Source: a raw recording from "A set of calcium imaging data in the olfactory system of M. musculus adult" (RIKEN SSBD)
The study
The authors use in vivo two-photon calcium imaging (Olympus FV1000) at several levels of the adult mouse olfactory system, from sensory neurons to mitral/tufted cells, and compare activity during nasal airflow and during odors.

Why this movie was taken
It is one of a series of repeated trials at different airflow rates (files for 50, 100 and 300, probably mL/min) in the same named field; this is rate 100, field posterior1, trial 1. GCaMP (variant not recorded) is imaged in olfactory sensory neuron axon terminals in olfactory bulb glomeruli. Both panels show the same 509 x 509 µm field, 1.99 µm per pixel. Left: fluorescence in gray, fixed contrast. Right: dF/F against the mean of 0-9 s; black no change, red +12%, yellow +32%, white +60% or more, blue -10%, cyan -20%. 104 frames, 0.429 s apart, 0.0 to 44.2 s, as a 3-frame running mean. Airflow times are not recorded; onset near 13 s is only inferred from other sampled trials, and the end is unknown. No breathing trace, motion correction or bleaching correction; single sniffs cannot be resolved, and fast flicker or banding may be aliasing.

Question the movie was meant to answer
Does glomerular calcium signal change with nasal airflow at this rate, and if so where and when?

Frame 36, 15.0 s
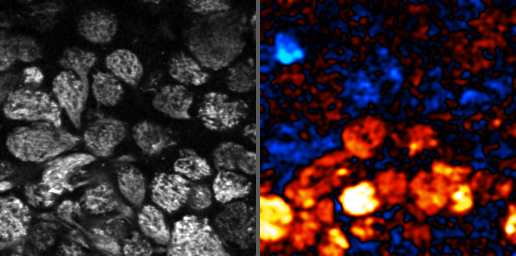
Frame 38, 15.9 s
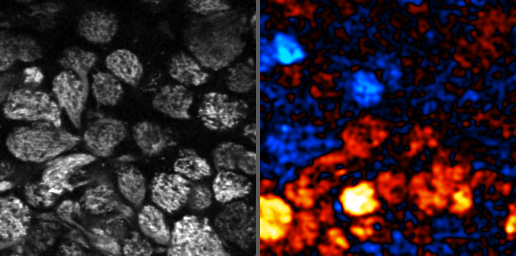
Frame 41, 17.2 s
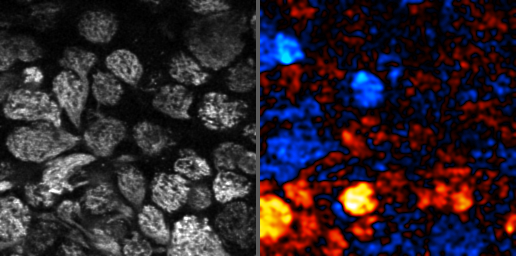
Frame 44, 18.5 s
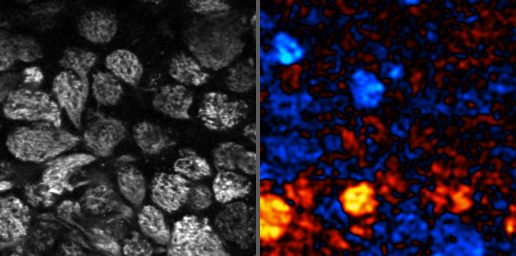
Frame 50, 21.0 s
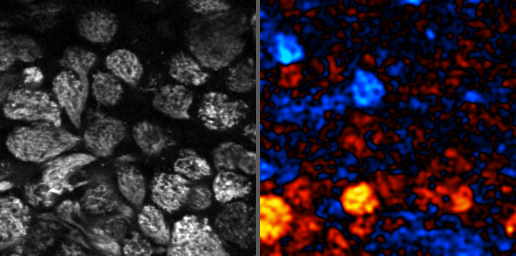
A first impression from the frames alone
Sensory terminals in several glomeruli lose calcium signal during the airflow-timed response. Seen: while other glomeruli rise, these fall below their means within their own outlines and recover as the responders switch off at 24-27 s. The glomerulus beside the teardrop drops first and furthest, about 12% below its mean by 15.9 s. The earlier comparison of five other trials found the same dips, and at rate 50 they persisted after the excited glomeruli in this field were back at or below rest. Established: GCaMP can fall only where there was resting calcium signal to lose, and GABA-B and D2 receptors can reduce calcium entry into these terminals. Inference: steady flow may lower tonic firing of the neurons' own somata, for example by removing ambient odor or changing breath-driven input, rather than only recruiting inhibition from active neighbours. A flow-driven suppression of primary sensory input would be more surprising than bulb inhibition.

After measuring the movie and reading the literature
Airflow dims some smell-input clusters while brightening others
When a roughly 10-second stream of air enters a mouse's nose, five of the brain's smell-input clusters in this field lose about 4-27% of their resting calcium signal while others brighten, and the same five dim in all six recordings checked, though why is untested.

The cause of these dips is untested: no soma imaging, drug, filtered-air or calcium-insensitive control exists here. The dips themselves are well supported.

A glomerulus gathers axons of sensory neurons sharing one odorant receptor, so its calcium signal reads one receptor channel. The first reader said that some glomeruli dim while others brighten when air flows. That is true, and other trials show it better than this one. Flow responses begin at about 13.3 s in all six movies; where excitation is sustained (100 and 300) it starts to decay at about 23.5 s. In that window five distinct glomeruli (7 of 35 segmented regions, two of them split) fall more than 4% in 6 of 6 movies; the pre-flow null gave 2 of 35 in the main movie and none elsewhere. The one beside the teardrop loses 21-27%. The oval glomerulus rises before it falls and is positive at rate 300, so it is a different, biphasic response.

The drop looks like calcium rather than optics. Lateral motion is at most 0.32 px, the beside-teardrop drop stops at its edge in five of six movies (50_3 has a field-wide fall), and the fine pattern is scaled rather than replaced. A blood-absorption change limited to one glomerulus cannot be excluded.

Two causes remain close. Less tonic firing of the neurons themselves (about 42%) fits three facts: at rate 50 no region is above +8% by 20-23.4 s, yet 6 and 8 regions stay below -8%; beside-teardrop depth is the same at 50 and 300 while summed excitation grows more than tenfold; and depth does not follow distance from excited glomeruli. Presynaptic inhibition in the bulb (about 35%) fits the other four glomeruli, which all deepen at rate 300, and the slight lag of dips behind excitation, which is near the time resolution. A slow inhibitory tail, or active glomeruli outside the field, could also explain persistence. The flat-rate argument therefore rests on one glomerulus, one movie at 300, and a lower resting level there.

The probable source (Iwata 2017, inferred) could not be opened, and the file name suggests its Figure 1D may display this field. Of the papers opened, the nearest is PMC7335155, where odors lower signals at sensory terminals. PMC13116878 mentions slight falls in some glomeruli under air and odor manipulations, but no significant clean-air effect. What is left as new is a repeatable, flow-timed fall at sensory terminals without added odor, in one field.

Deciding tests: image the sensory somata during the same flow step, compare filtered with room air, and block GABA-B/D2 at the bulb.

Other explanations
1. Presynaptic inhibition through GABA-B/D2, about 35%. For: 4 of 5 dips deepen at 300; fitted onsets of the clean dips (mostly 13.5-14.1 s) follow first visible excitation (13.3 s), a lag near one frame under 3-frame blur, so weak. Against: dips outlast imaged excitation at rate 50; one glomerulus is flat with rate; GABA-B control is described as largely intraglomerular (PMC7335155). A slow metabotropic tail could explain persistence.
2. Undershoot after excitation, about 10% as the main cause. Fits oval (rise first in 6 of 6) and the late dip of the round responder at rate 50 (-5 to -6%). The five dipping glomeruli are already down or near rest at 14-15.5 s in all six movies.
3. Depth shift, motion or blood absorption, about 8%. Against: frame-shift range 0.04-0.32 px; the beside-teardrop dip fades to 0 to -5% by 3-6 px outside its edge, except in 50_3 (-9 to -10% there, field-wide drift); fine pattern is scaled (slope 0.65-0.75, intercept small) not replaced. For: pattern correlation does fall somewhat (0.987 to 0.956-0.984), as it also does in non-responders; no reference label; blood changes confined to one glomerulus cannot be excluded.
4. Bleaching or other, about 5%. Signals recover, but 50_3 has field-wide decline (median -8.4%), subtracted.

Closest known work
Nearest opened: PMC7335155 (passages): inhibitory odor responses in OSN glomeruli, easier to detect than in somata, with airflow constant at 100 mL/min. Same: OSN terminals falling below rest. Differs: odor, not flow onset.
PMC13116878 (passages plus one 12,000-character section): awake mice, basal glomerular calcium partly from airflow-evoked OSN spiking and slightly from ambient odor; some glomeruli slightly fell or rose in room-air, clean-air (300 mL/min) and long-odor manipulations, but clean air gave no significant change, which weighs mildly against ambient-odor washout. Differs: Twitch-2B in mixed cells, minutes-long, no flow step.
PMC6597857 (passages): suppression of tufted/mitral cells by clean-air inhalation. Differs: output cells.
PMC3027679 (passages): deodorized flow changes mitral/tufted spontaneous activity in rat. Differs: output cells.
PMC5676773 (search opening only): in fly, odors inhibit basal OSN firing.
Not open: Inagaki 2020 Cell Reports (title/citation only), Iwata 2017, PMC6596515 (Wu 2017), PMC8260259.
Left as new, as far as open papers show: a repeatable, flow-timed fall at sensory terminals without added odor.

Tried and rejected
Motion, focus/texture change, drift, dark-background bleed, saturation and distance to excited glomeruli were tested. Saturation: 0 in beside teardrop, 2-4.5% of pixels in the bright glomerulus, which would only hide part of its dip. The averaging cannot create the dips: the 3-frame mean blurs time by about one second but not a 7 s mean; the dF/F panel was not used; the gamma was inverted, though 8-bit rounding, light smoothing and an unsubtracted offset (background about 1.7-2 of 255) could slightly alter percentages. The field was not cropped in time. The blue glomerulus at (25,50) was excluded: in the main movie it falls before flow (-14.5% at 9.5-12 s), and at 50 and the repeat-100 trials it rises after flow. My earlier count of 8 regions, not non-responder corrected and double-counting split glomeruli, is withdrawn. Onset and recovery fits are unstable for small dips.

